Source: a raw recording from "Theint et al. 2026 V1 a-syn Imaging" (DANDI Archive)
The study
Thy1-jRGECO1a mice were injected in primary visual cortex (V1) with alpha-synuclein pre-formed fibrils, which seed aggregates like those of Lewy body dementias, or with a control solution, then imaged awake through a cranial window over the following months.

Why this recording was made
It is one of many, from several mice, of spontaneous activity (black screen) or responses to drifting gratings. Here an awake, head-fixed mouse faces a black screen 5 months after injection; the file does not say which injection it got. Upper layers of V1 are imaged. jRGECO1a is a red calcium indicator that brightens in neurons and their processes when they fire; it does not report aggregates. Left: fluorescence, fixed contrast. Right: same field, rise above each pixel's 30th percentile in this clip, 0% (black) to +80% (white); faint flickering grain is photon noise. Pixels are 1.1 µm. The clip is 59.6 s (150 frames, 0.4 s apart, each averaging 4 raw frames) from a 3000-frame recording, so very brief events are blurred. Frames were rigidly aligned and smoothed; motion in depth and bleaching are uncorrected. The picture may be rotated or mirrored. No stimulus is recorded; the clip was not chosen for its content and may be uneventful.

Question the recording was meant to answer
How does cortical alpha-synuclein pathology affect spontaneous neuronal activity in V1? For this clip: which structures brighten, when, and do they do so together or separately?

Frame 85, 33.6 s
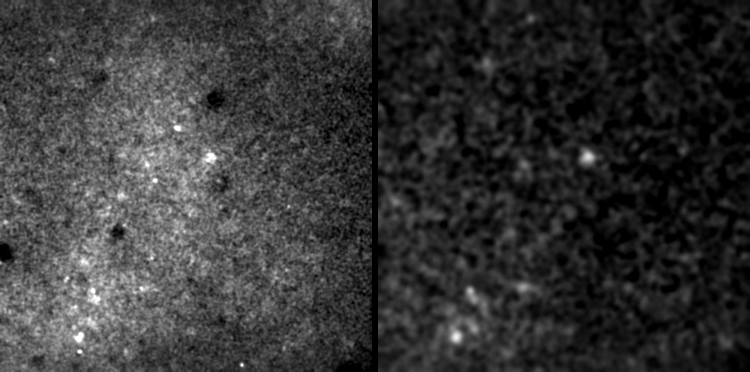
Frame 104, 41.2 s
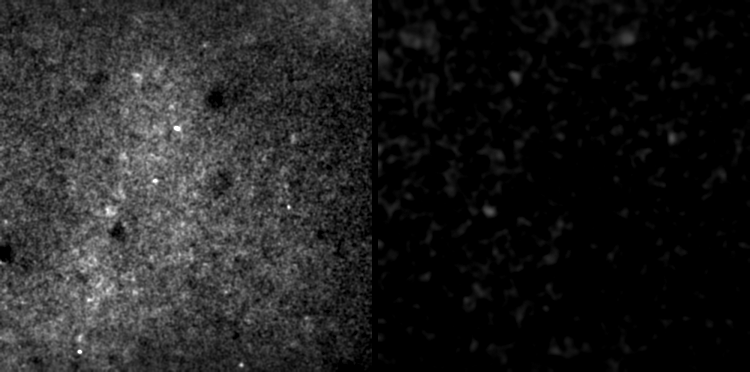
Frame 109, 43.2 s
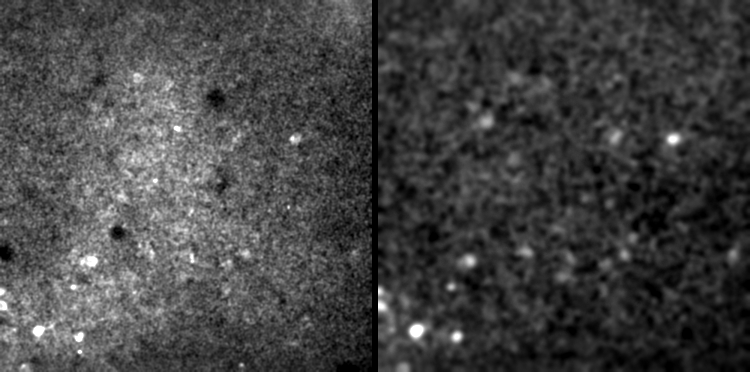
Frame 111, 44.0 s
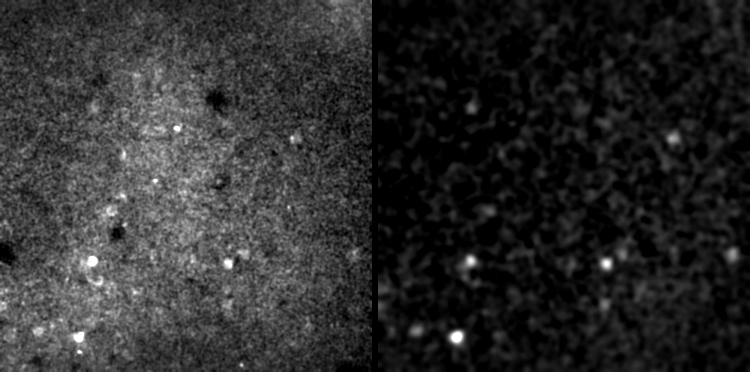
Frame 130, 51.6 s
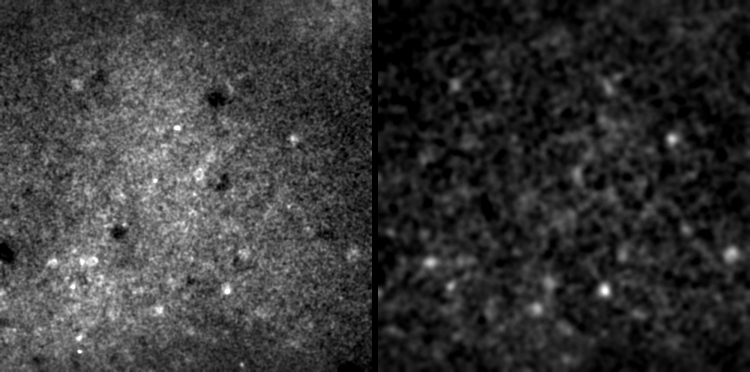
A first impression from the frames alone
A cell with no clear signal for the first half minute becomes repeatedly or persistently active, even through the lull, with a distant partner. Seen: the soma right of the upper vessels does not stand out in the frames shown up to 34.0 s. It is then raised in the same place at 35.6, 37.2 (weakly), 38.8, 40.8 and 41.2 (faintly), 43.2, 44.0, 45.6 (faintly), 51.6 and 52.4 s. It is among the few structures still visible in the lull. The right-edge structure shows the same late appearance and is raised with it at 35.6, 43.2, 44.0, 51.6 and 52.4 s. Inference: the active set of cells may have changed around 35 s, as with a change of cortical state or ensemble; a slow shift in depth bringing new cells into the plane is the main rival.

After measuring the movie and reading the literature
Two distant neurons fire together, mostly late
Two nerve cells about 140 µm apart in one mouse's visual cortex, nearly quiet for the first half minute of a one-minute clip, then brightened together three times; tissue moving in depth does not explain the better-seen cell, and the behaviour looks like ordinary irregular spontaneous activity.

First, what could not be tested. The clip is 60 s of a 300 s recording, so 'late' means late in this excerpt; the cells may have been active before it. No z-stack, behaviour record or injection identity was available, and the source paper could not be opened.

Two neurons, A right of the upper vessels and B at the right edge, do become more active after 34 s: A's mean rises from 0.02 to 0.22, B's from 0.03 to 0.14. Each has five clear bouts, three shared. They are the only 2 of 63 active cells in all three bursts and the best of 1953 pairs (r = 0.67), just unusual against shifted data (p = 0.044).

The first description needs narrowing. A fired at 23 s and B rose at 21 and 33 s. In the lull, A shows only the tail of a bout that B did not share. A's late start is not unusual for the most extreme of 63 cells (p = 0.095).

If a depth shift had brought A into view, its resting outline should be missing early. It is present from the first six seconds, and looks alike in quiet frames before and after (r = 0.94). Landmarks keep their contrast. Recording 755 shows the same field with both cells briefly active. B has no clear outline, so depth is less firmly excluded for it, and the picture does change slightly (0.969 against 0.980).

Did the active set change? Early and late patterns differ (p = 0.001; binary events p = 0.012), but with clipped events p = 0.07, and sites without activity show a weaker split at the same time (p = 0.066). The best split is 24 s, not 35 s. With binary events, 1 of 5 other movies shows it, and its inactive sites do too. A real change of active set in this clip is likely but modest; a switch at 35 s is unsupported. 

Processing is an unlikely source. I used the fluorescence panel, not the percentile panel; odd and even frames agree; alignment shift is at most 0.1 px. Averaging four raw frames hides order below 0.4 s. 

Changing ensembles in awake V1 are in print (PMC8376248), as are slow rate changes tied to arousal (PMC6458908); arousal here is inference. What remains is one pair in one clip: ordinary spontaneous activity, with nothing to say about alpha-synuclein.

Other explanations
1. Depth shift bringing cells into the plane (about 3% as main cause for A, 8% for B). Against, 1 of 2 cells clearly: A's outline is present before and after. Vessel and bright-spot contrasts are flat over ten bins; background likeness does not fall with lag (0.88-0.89 throughout). For: quiet-pixel early/late correlation 0.969 against 0.980 for random splits; inactive sites drift slightly (p = 0.066); similarity to 755's plane varies from 0.84 to 0.88 over bins; B has no clear resting outline (local r 0.89). No z-stack, so depth was not measured directly. 
2. Sparse random timing plus the viewer's choice (about 50% for the late onset alone). For: p = 0.095. Less good for the correlation (p = 0.044, itself near the threshold). 
3. Shared brightness or display artefact (about 2%). Against: ring subtraction, left-panel measurement, at most 10 of 63 ROIs in a burst, A's unshared bout. 
4. A true ensemble with an 8.4 s rhythm (about 7%). For: late autocorrelation peaks at 8.4 s in both cells (0.38, 0.53). Against: three cycles; population peak only 0.18; apart from A and B, only 1 cell joins two bursts. 
5. Alpha-synuclein effect: cannot be tested; injection not given.

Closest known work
Nearest: PMC8376248 (opened, passages), Perez-Ortega et al. 2021. Same: spontaneous coactive ensembles in layer 2/3 visual cortex of awake mice, tested against circular shifts; ensembles may be transient, some cells follow locomotion. Differs: sessions and days, GCaMP6, no fibrils. Left as new: nothing but this one pair in one clip. 
PMC6458908 (opened, passages), Okun et al. 2019. Same: single cells change rate over tens of seconds, a substantial proportion against the population, largely following arousal. Differs: frontal cortex probes, arousal measured. 
PMC8643497 (opened, passages): fibril-seeded mice, awake two-photon. Spontaneous activity raised; pair correlation raised in whisking, not when stationary. Differs: somatosensory cortex, striatal seeding, group averages. 
PMC11015011, PMC9197391 (abstracts only): V1 ensembles, not the same observation.

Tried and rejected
Depth drift as main cause: rejected for A, less firmly for B. Sorted raster: sorting alone makes a sequence; replaced by window vectors against circular shifts. My earlier view that turnover is general in the dataset: withdrawn after the inactive-site and binary-event controls. In 6046 the inactive sites show a strong block (0.54, p = 0.001) while active cells show none (p = 0.49), so this statistic does pick up background drift. My earlier phrase 'decoupled under gratings': withdrawn, r is 0.25. Late-onset count: 4 against a null of 0-4, no excess. Rhythm: three cycles, a lead only. Lead or lag: peak at zero frames, no order at 0.4 s.

